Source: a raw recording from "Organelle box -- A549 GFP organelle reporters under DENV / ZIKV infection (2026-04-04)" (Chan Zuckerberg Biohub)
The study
Live A549 human lung adenocarcinoma cells, each well carrying one GFP-tagged organelle marker, were imaged in 3D on a spinning-disk confocal in uninfected, Dengue virus and Zika virus wells (one well each for this marker). It is a collection of organelle reporters under infection; this field was not chosen for what it shows and may be uneventful.

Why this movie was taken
It is one of 9 fields from the Zika virus well (C3) with GFP-tagged NCLN, an endoplasmic reticulum marker. Companion movies show other Zika fields, uninfected (C1) and Dengue (C2) wells with the same layout and fixed contrast. Left: GFP, maximum projection (may not span the whole cell depth), reduced in size, gamma 0.7; brightest parts can saturate. Right: label-free phase of the same field, one plane. 0.352 µm per pixel. Five frames, at 0, 6, 12, 18 and 24 h after the first; filming began a few hours after virus was added, dose not given. No channel reports which cells are infected. Cells can move, divide or detach unseen between frames. Bleaching, drift and focus are uncorrected; fields of one well may overlap and are not independent replicates.

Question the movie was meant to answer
Do the ER reporter's distribution and brightness, and the cells' shape and number, change over 24 h in the Zika virus well, and if so, how and in which cells?

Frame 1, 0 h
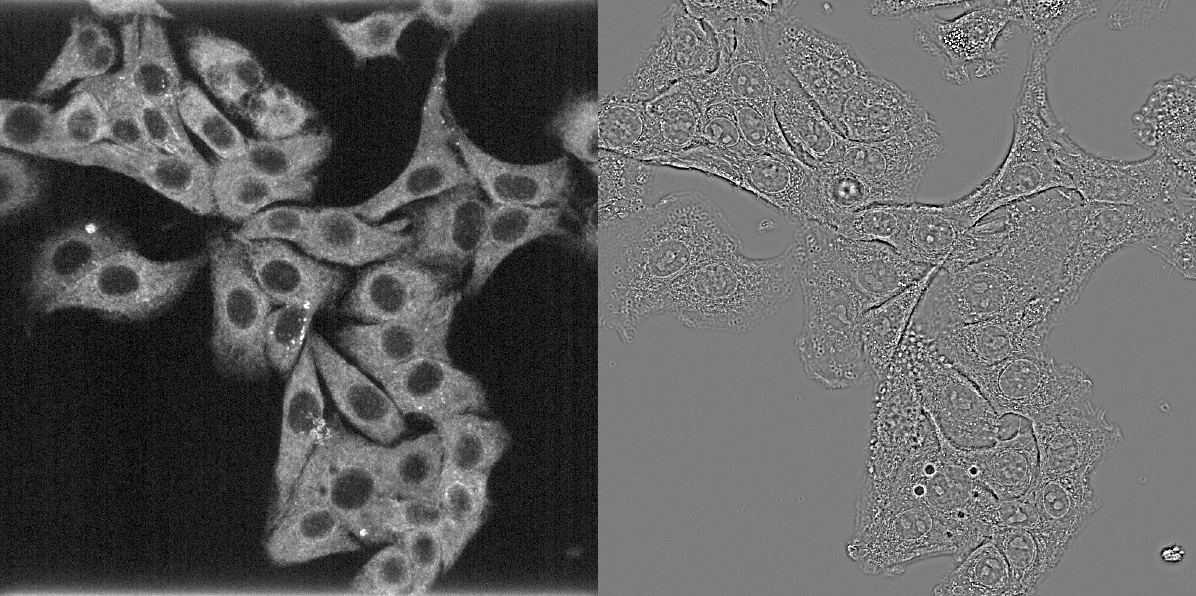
These A549 lung epithelial cells carry GFP on nicalin (NCLN), an ER membrane protein. In other work, nicalin, with TMEM147 and NOMO, joins ribosome-bound translocons that help insert proteins with many membrane spans. Zika virus depends on this membrane: its RNA is translated at the ER into a polyprotein threaded repeatedly through the bilayer, and its replication compartments form as ER invaginations, often gathered beside the nucleus. The experiment asks whether the ER reorganises, and the cells change, as infection could progress.

At this point, a few hours after virus addition, the ER looks largely ordinary. NCLN-GFP extends through the cytoplasm, is excluded from the oval nuclei, fades toward thin cell margins and edges some nuclei; individual tubules are not resolved. Most cells are flat, spread and joined in islands with open space to grow into, and phase shows nuclei with distinct nucleoli.

Cells already differ, though. A brighter cell at the edge of the upper island has rounded gaps in its ER signal, probably vacuoles or other excluded organelles, and a few cells hold bright puncta, possibly lysosomal material, autofluorescence or reporter aggregates. With no infection marker, neither feature identifies an infected cell; both serve as a baseline.

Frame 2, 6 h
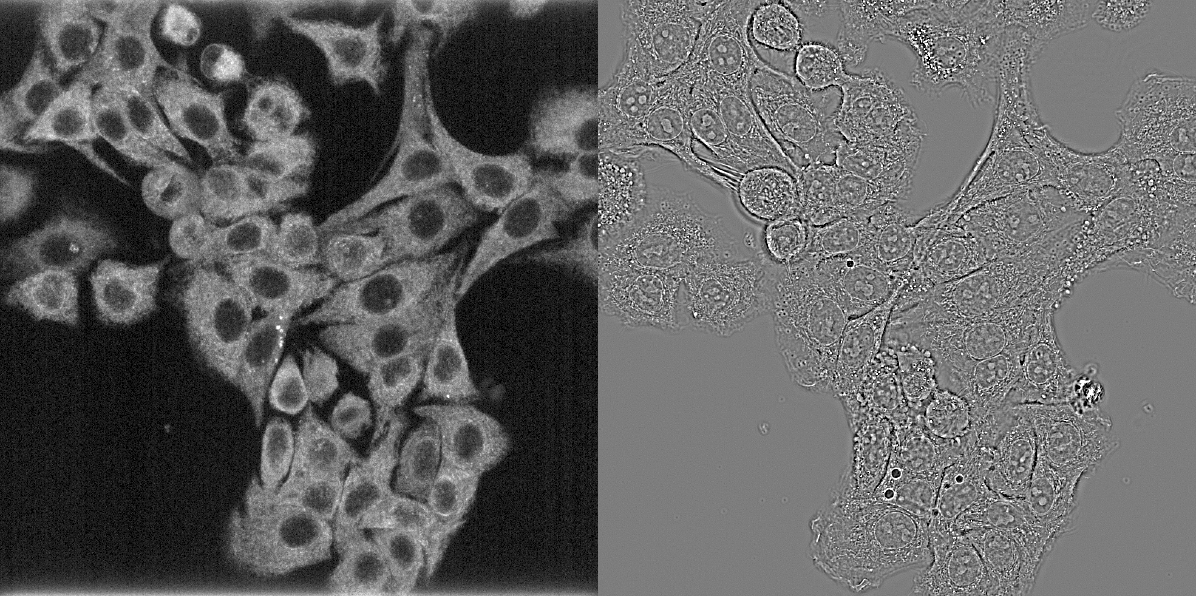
The population is mainly dividing, so this interval shows growth more clearly than virus damage. In the isolated group left of the islands, a dim flat cell remains, but its brighter neighbour has probably divided: two smaller cells now sit in its place. Where the islands meet, two cells have rounded up, and the larger has a slanted bar free of NCLN, as expected when chromosomes exclude the ER in mitosis. Smaller cells also fill the lower island. At the far right, a cell that was granular and blebbed at 0 h has probably spread flat, since a flat cell now occupies its place.

Two rounded cells above the upper island are brighter, one with NCLN massed to one side of its nucleus. Rounding stacks more ER into each projected pixel, so this need not mean more reporter. Mitosis or recent division is likely, but early virus-induced rounding cannot be excluded.

In spread cells NCLN still fills the cytoplasm around dark nuclei, with no widespread perinuclear clumping. The punctate cell in the central island keeps its spots, so they are long-lived and its ER otherwise looks ordinary. One refractile, granular body with little NCLN now clings to the edge of the lower island, probably the remains of a dead cell.

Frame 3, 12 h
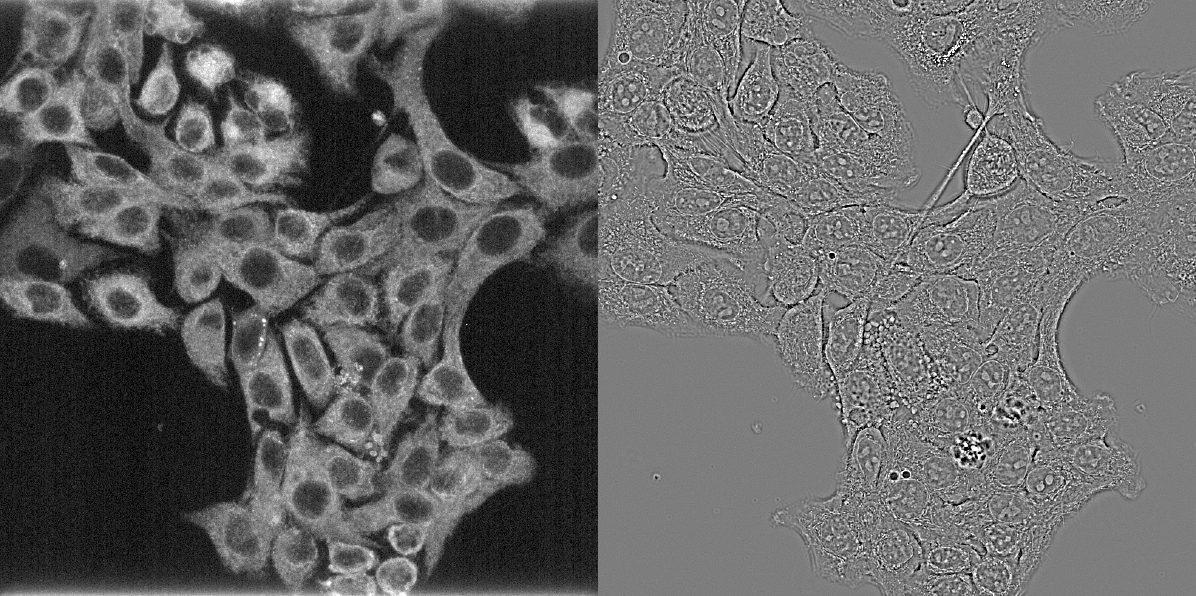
Growth still dominates, but a few cells now hold their ER unevenly. Where the islands meet, flat cells with interphase nuclei have replaced the rounded pair, which fits completed mitosis and respreading, though six-hour gaps hide the lineages. The two small cells left of the islands have also flattened, as daughters would. Division continues elsewhere: a cell on the bridge of cells joining the central island to the upper field edge has newly rounded up, probably for mitosis.

At the outer edge of the upper island, NCLN is now massed beside the nucleus in a bright cell and a smaller neighbour. At the far right, two adjoining cells already hold dense masses beside their nuclei with little NCLN elsewhere, although phase shows them spread. In other work, Zika concentrates ER into large perinuclear clusters that contain viral proteins [PMC10754076], so these cells are candidates for infection. Cell thickness, overlap or recent division could produce a similar picture, and most cells keep an even cytoplasmic ER.

Two granular clumps with fluorescent puncta lie over the central and lower island, probably remnants of dying cells; one may be the body that clung to the lower island at 6 h. Death also occurs in uninfected cultures, so its cause is unknown. The old puncta persist, arguing against a new response.

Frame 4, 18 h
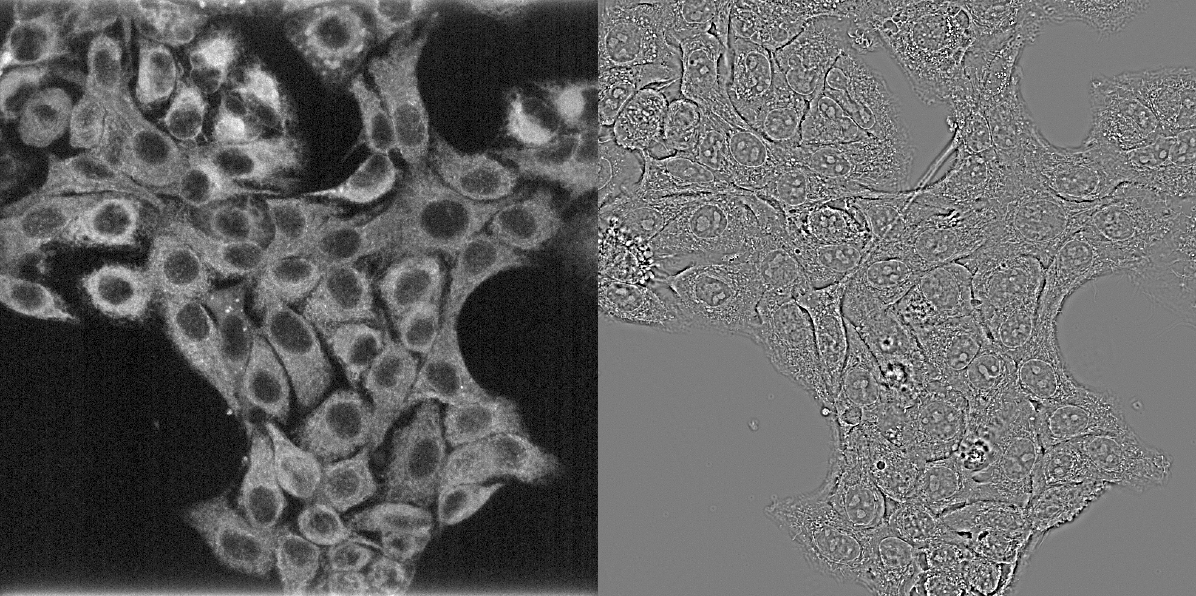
More cells now hold their ER strongly to one side, so the 12 h candidates have become more convincing. At the outer edge of the upper island, NCLN has condensed into dense masses beside dark nuclei, leaving little signal elsewhere in the cytoplasm, and the two far-right cells keep the same pattern they had at 12 h. The cells on the island edge stay spread in phase, which makes mitotic rounding unlikely. Neighbouring cells now also carry one-sided NCLN. This fits Zika infection: in other work on A549 cells, replication vesicles and modified ER gather on one side of the nucleus, in most Zika-infected cells by a day [PMC13288479]. The clustering fits local spread, but sibling cells, ER stress or strong reporter expression could look similar.

At the top of the field, a cell next to the bridge shows a second change: its NCLN has broken into bright beads around the nucleus. This could be ER fragmentation or aggregation, of unknown cause.

Most cells in the central and lower islands keep an even ER and crowd together, so any response is cell by cell. The rounded cell on the bridge has given way to a flatter one with NCLN in a crescent on one side of its nucleus, and small cells beside it suggest that it divided.

The dim cell left of the islands is no longer recognisable, and a coarse granular clump with little NCLN lies there in phase. It has probably died, from an unknown cause.

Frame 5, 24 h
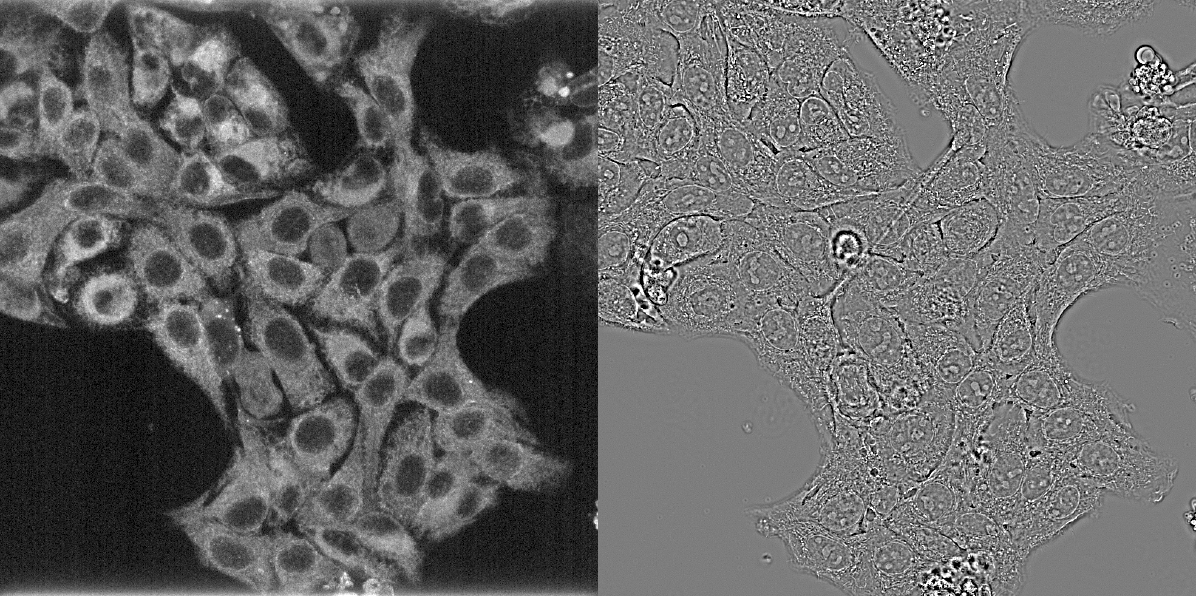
The ER change persists in a minority of cells while most of the epithelium looks ordinary. At the outer edge of the upper island, several adjoining cells still hold dense NCLN beside dark nuclei, and some of these masses look patchier, with rounded gaps. Because the cells remain spread and the pattern has lasted, passing mitosis is unlikely. Virus-driven ER remodelling is the leading explanation: three uninfected fields show only isolated one-sided cells at this time, whereas two other Zika fields show many condensed masses. With one well per condition, a viral marker is still needed.

At the far right, where two candidate cells lay, phase now shows rounded, granular, blebbed bodies, and NCLN has collapsed into compact blobs. These cells are probably dying, perhaps as a late effect of infection, although blebbing alone is weak evidence because a blebbed cell also stood here at 0 h and a flat one had replaced it by 6 h.

Beside the earlier debris at the left, one cell has shrunk and another holds a thick ER ring, while flat neighbours have spread into the gap. New granular clumps at the lower edge and over the formerly beaded cell at the top suggest further death. A few rounded or compact cells in the central island, seen in both channels, suggest that division continues. Elsewhere NCLN remains even, so there is no population-wide ER collapse.

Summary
NCLN marks the ER membrane of A549 cells, where nicalin is thought to assist multi-span protein insertion and where Zika translates its polyprotein and builds replication compartments. At 0 h, NCLN fills the cytoplasm around dark nuclei in most cells. One brighter cell on the edge of the upper island already has rounded gaps in its ER. By 6 h, several cells have rounded up, one with a chromosome-like bar free of NCLN, and by 12 h flat cells occupy these sites, so division probably dominates early. From 12 h, a few cells in the upper island and two at the far right mass NCLN beside the nucleus. By 18 h more cells do so and their surrounding cytoplasm is depleted, although the island cells remain spread. At 24 h the change persists in adjoining island cells, while the far-right cells have rounded and blebbed. Granular debris marks scattered death from 6 h onward. The central and lower islands keep a mostly even ER and become more crowded.

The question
The movie answers partly. NCLN distribution and local brightness change in a minority of cells: a few at 12 h and more at 18 and 24 h, mainly at the outer edge of the upper island and at the far right. Two cells left of the islands also develop bright perinuclear ER by 18 h, and one cell at the top has beaded NCLN at 18 h. Most other cells show no lasting change. Cell number rises despite some death, from roughly 40 to more than 60 visible nuclei, and NCLN-covered area grows from about 44% to 60% of the field; movement across the field edges prevents a strict count. Shape changes include rounding that recurs through the movie, as dividing cells would show, and late blebbing at the far right. Three uninfected fields also grow and show only isolated one-sided cells, whereas two other fields of the Zika well show many condensed masses, some with large vacuoles, by 24 h. The comparison favours a Zika effect and makes this a mildly affected field. With one well per condition and no infection marker, it cannot establish the cause in any one cell.

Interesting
1. Altered cells cluster. Condensed ER goes from a few cells at 12 h to several adjoining cells at 18–24 h in the upper island. This could reflect local viral spread or inheritance by siblings. Confidence is high for the clustering and low for its cause. Frequent imaging for lineage tracing, followed by viral envelope or double-stranded RNA staining, would separate them.

2. The ER takes two forms: one-sided masses in the upper island and more symmetric rings in cells left of it, one still thick at 24 h. In A549 cells, Zika replication vesicles are reported to shift from a symmetric perinuclear distribution to one side of the nucleus [PMC13288479], so these could be stages of one response. However, compact uninfected cells also show bright rings, so the ring could simply reflect a thicker cell. Confidence is moderate for the difference. Full-depth 3D imaging with a cytosolic volume marker and viral staining would test this.

3. Rounded gaps accompany bright ER, already in one cell at 0 h and among the masses at 24 h. Zika causes ER-derived vacuolation in other cells [PMC6971992], but uninfected fields also contain a few bright cells with gaps, so gaps alone do not mark infection. Confidence is low. Luminal ER and endolysosomal markers, electron microscopy and viral staining would identify them.

